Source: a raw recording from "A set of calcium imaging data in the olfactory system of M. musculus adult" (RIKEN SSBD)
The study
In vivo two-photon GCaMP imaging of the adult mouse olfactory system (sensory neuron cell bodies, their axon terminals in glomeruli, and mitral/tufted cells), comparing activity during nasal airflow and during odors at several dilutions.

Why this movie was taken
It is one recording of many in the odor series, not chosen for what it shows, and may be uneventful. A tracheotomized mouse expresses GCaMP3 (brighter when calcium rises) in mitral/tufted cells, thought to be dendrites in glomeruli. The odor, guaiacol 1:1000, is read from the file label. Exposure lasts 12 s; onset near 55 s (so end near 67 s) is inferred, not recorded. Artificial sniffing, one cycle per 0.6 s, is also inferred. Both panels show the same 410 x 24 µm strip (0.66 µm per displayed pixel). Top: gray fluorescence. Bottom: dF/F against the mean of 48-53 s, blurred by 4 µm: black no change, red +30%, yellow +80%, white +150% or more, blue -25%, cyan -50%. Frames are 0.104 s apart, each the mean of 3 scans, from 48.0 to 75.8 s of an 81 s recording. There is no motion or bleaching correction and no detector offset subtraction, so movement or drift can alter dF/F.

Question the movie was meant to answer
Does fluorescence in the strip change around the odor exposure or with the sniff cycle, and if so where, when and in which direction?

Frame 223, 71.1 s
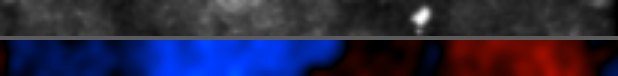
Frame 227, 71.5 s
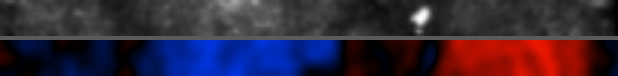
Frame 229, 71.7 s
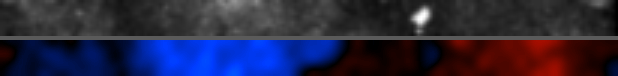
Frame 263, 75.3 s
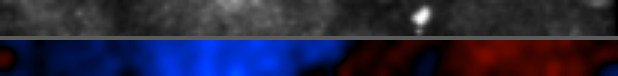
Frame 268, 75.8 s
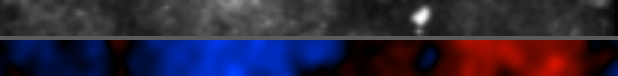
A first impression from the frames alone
The strongest glomerulus skips two beats after odor, then starts a new 0.6 s rhythm it barely had before. Seen: these tufts pulse only about 3% in clean air. After the last odor pulse at 66.7 s they decay smoothly to about 9% above baseline by 68.2 s, nearly missing two beats. From 68.4 s they pulse by about 13% for more than 7 s with little decline. Calcium clearance or simple washout of odor from mucus should fade steadily, not pause and restart. Inference: either a trace of guaiacol reaches the nose again (line dead volume, desorption), or the axons recover from adaptation and then respond more strongly to airflow or residual odor. The notes report the same sequence in three repeat trials.

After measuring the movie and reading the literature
Smell unit pauses, then pulses after odor ends
In four of four repeat recordings from one site in a mouse smell center, the unit most excited by guaiacol showed no strong pulse for two sniffs after its last odor pulse, then pulsed with each sniff three to five times more strongly than before the odor for about seven seconds, for a reason that these movies cannot settle.

The cause of this event is untested: there is no blank-valve trial, gas trace at the nostril, lower dilution or pause in sniffing. What is seen is one glomerulus in one field, in 4 of 4 trials of one odor.

The glomerulus most excited by guaiacol gives its last large pulse one beat before the inferred 12 s mark, decays, and gives no strong pulse for two sniffs. On the third it restarts, grows for about five beats, and pulses with each sniff to the end of the movie. Odor onset varies by about 0.5 s between trials and the restart follows it, always three beats after the last odor pulse. From the third beat on, 47 of 48 beats exceed their trial's pre-odor maximum, at 3.4-4.8 times the pre-odor mean.

The gap needs careful wording. A pulse of the later size would have been seen, but the first empty beat is not clearly below the small clean-air pulse; only the second is, in 4 of 4. A neighbouring airflow-driven glomerulus pulses throughout, so sniffing did not stop.

Could processing have made it? Averaging three scans leaves nearly six frames per beat, and the neighbour's beats are resolved through the gap. The gray panel gives the same ratios, and 40 of 40 subregions agree. Bright-body motion is too small. The strip is an excerpt of a thin band ending at 75.8 s, so later decay and deeper tissue are unknown.

After restart the pulses lag the neighbour by 80-106 ms, near the clean-air 84-108 ms and unlike odor (-20 to +22 ms). That favours an enlarged airflow response. But the lag also grows as the odor response weakens, which favours weak odor acting later, and the restart lag drifts earlier, to 58-90 ms, in 4 of 4.

I prefer residual guaiacol revealed as adaptation or after-inhibition lifts (tau about 0.85 s), about 50%. Against it: little decline over 7 s; the other odor-driven glomerulus gains no rhythm; and the sniff-locked beats shrank only about a quarter to a third during odor, although the mean response fell about threefold. A true gain change (30%) is the main rival; the neighbour loses more than half its rhythm meanwhile, though its decline begins during odor. Delayed delivery is 15%.

The source paper could not be found. Post-odor activity in these glomeruli is known; in the nearest paper opened, PMC13066794, odor-excited glomeruli are suppressed afterwards. The sniff-counted gap and sustained restart are what is left as new.

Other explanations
1. Gain change: R's own weak clean-air response is enlarged by a peripheral or bulb-circuit change. About 30%. For: restart lag (80-106 ms) is close to clean air (84-108) and not to odor; no clear decline. Against: the lag drifts earlier, to 58-90 ms, in 4 of 4; L has an equal clean-air rhythm and strong odor drive but gains nothing; pre-odor R pulses may themselves be trace odor; weak odor also tends to act late.
2. Delivery artefact: clean flush for two sniffs, then dead volume or valve leak brings odor. About 15%. For: fixed timing, gradual rise. Against: a leak would be expected to decline; no gas record.
3. Release from lateral inhibition by M: under 5%. Mean R and M amplitudes anticorrelate (-0.92) but are two slow curves; trial residuals -0.49. M's beats already shrink during odor, and M's edge (x 125-170) keeps most of its rhythm, 0.15-0.18 against 0.19-0.21.
4. Movement, focus, display or a sniff pause: under 2%.
5. Calcium decay hiding full-size beats 1-2: under 2% by injection; decay hiding a small clean-air beat 1 is not excluded.

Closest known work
PMC13066794 (passages opened): nearest. Mitral/tufted glomerular GCaMP6f in awake mice, 5 s odors, nostril gas monitoring. Same: stimulus-specific activity long outlasting odor. Differs: odor-excited glomeruli are suppressed afterwards; passages read show no sniff-resolved gap and restart. Left as new: the sniff-counted gap followed by a sustained enlarged rhythm in the most excited glomerulus, in one field.
PMC3578271 (passages opened): juxtaglomerular cells with a transient offset response, not a sniff rhythm.
PMC6397952 (passages opened): mitral/tufted cells signal concentration drops on single sniffs, nearly all by firing less; could explain the gap, not the restart.
PMC5719977 (passages opened): mitral cells adapt to about 50% by 15 s of odor; no post-offset rhythm in passages read.
PMC4585128 (passages opened): 30 s odor lowers later glomerular responses for minutes, mostly peripheral; slower.
PMC8369031 (review, passages opened): adaptation recovering over 1-4 s; consistent time scale.
PMC7378796 (not opened, abstract only): sniff-locking of sensory and projection neurons.

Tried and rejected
Sniff pause: rejected, M pulses through the gap. Movement or focus: rejected, bright-body motion and background rhythm too small. Duplicates or saturation: none. Colour decoding: same result in gray panel. A local hot spot: 40 of 40 subregions agree. Decay masking full-size beats: rejected by injection. Noise as the pre-odor rhythm: rejected. Sniff-frequency drift as the lag shift: rejected, lag measured against M beat by beat. Complete silence in beat 1: withdrawn, not shown. Strong adaptation of the sniff-locked beats: not supported, only about a quarter to a third. Trial-level R-M coupling: -0.49 on four trials with dependent beats, too weak. Low R amplitude just after onset in a check is colour clipping. Opening trial 12 failed.

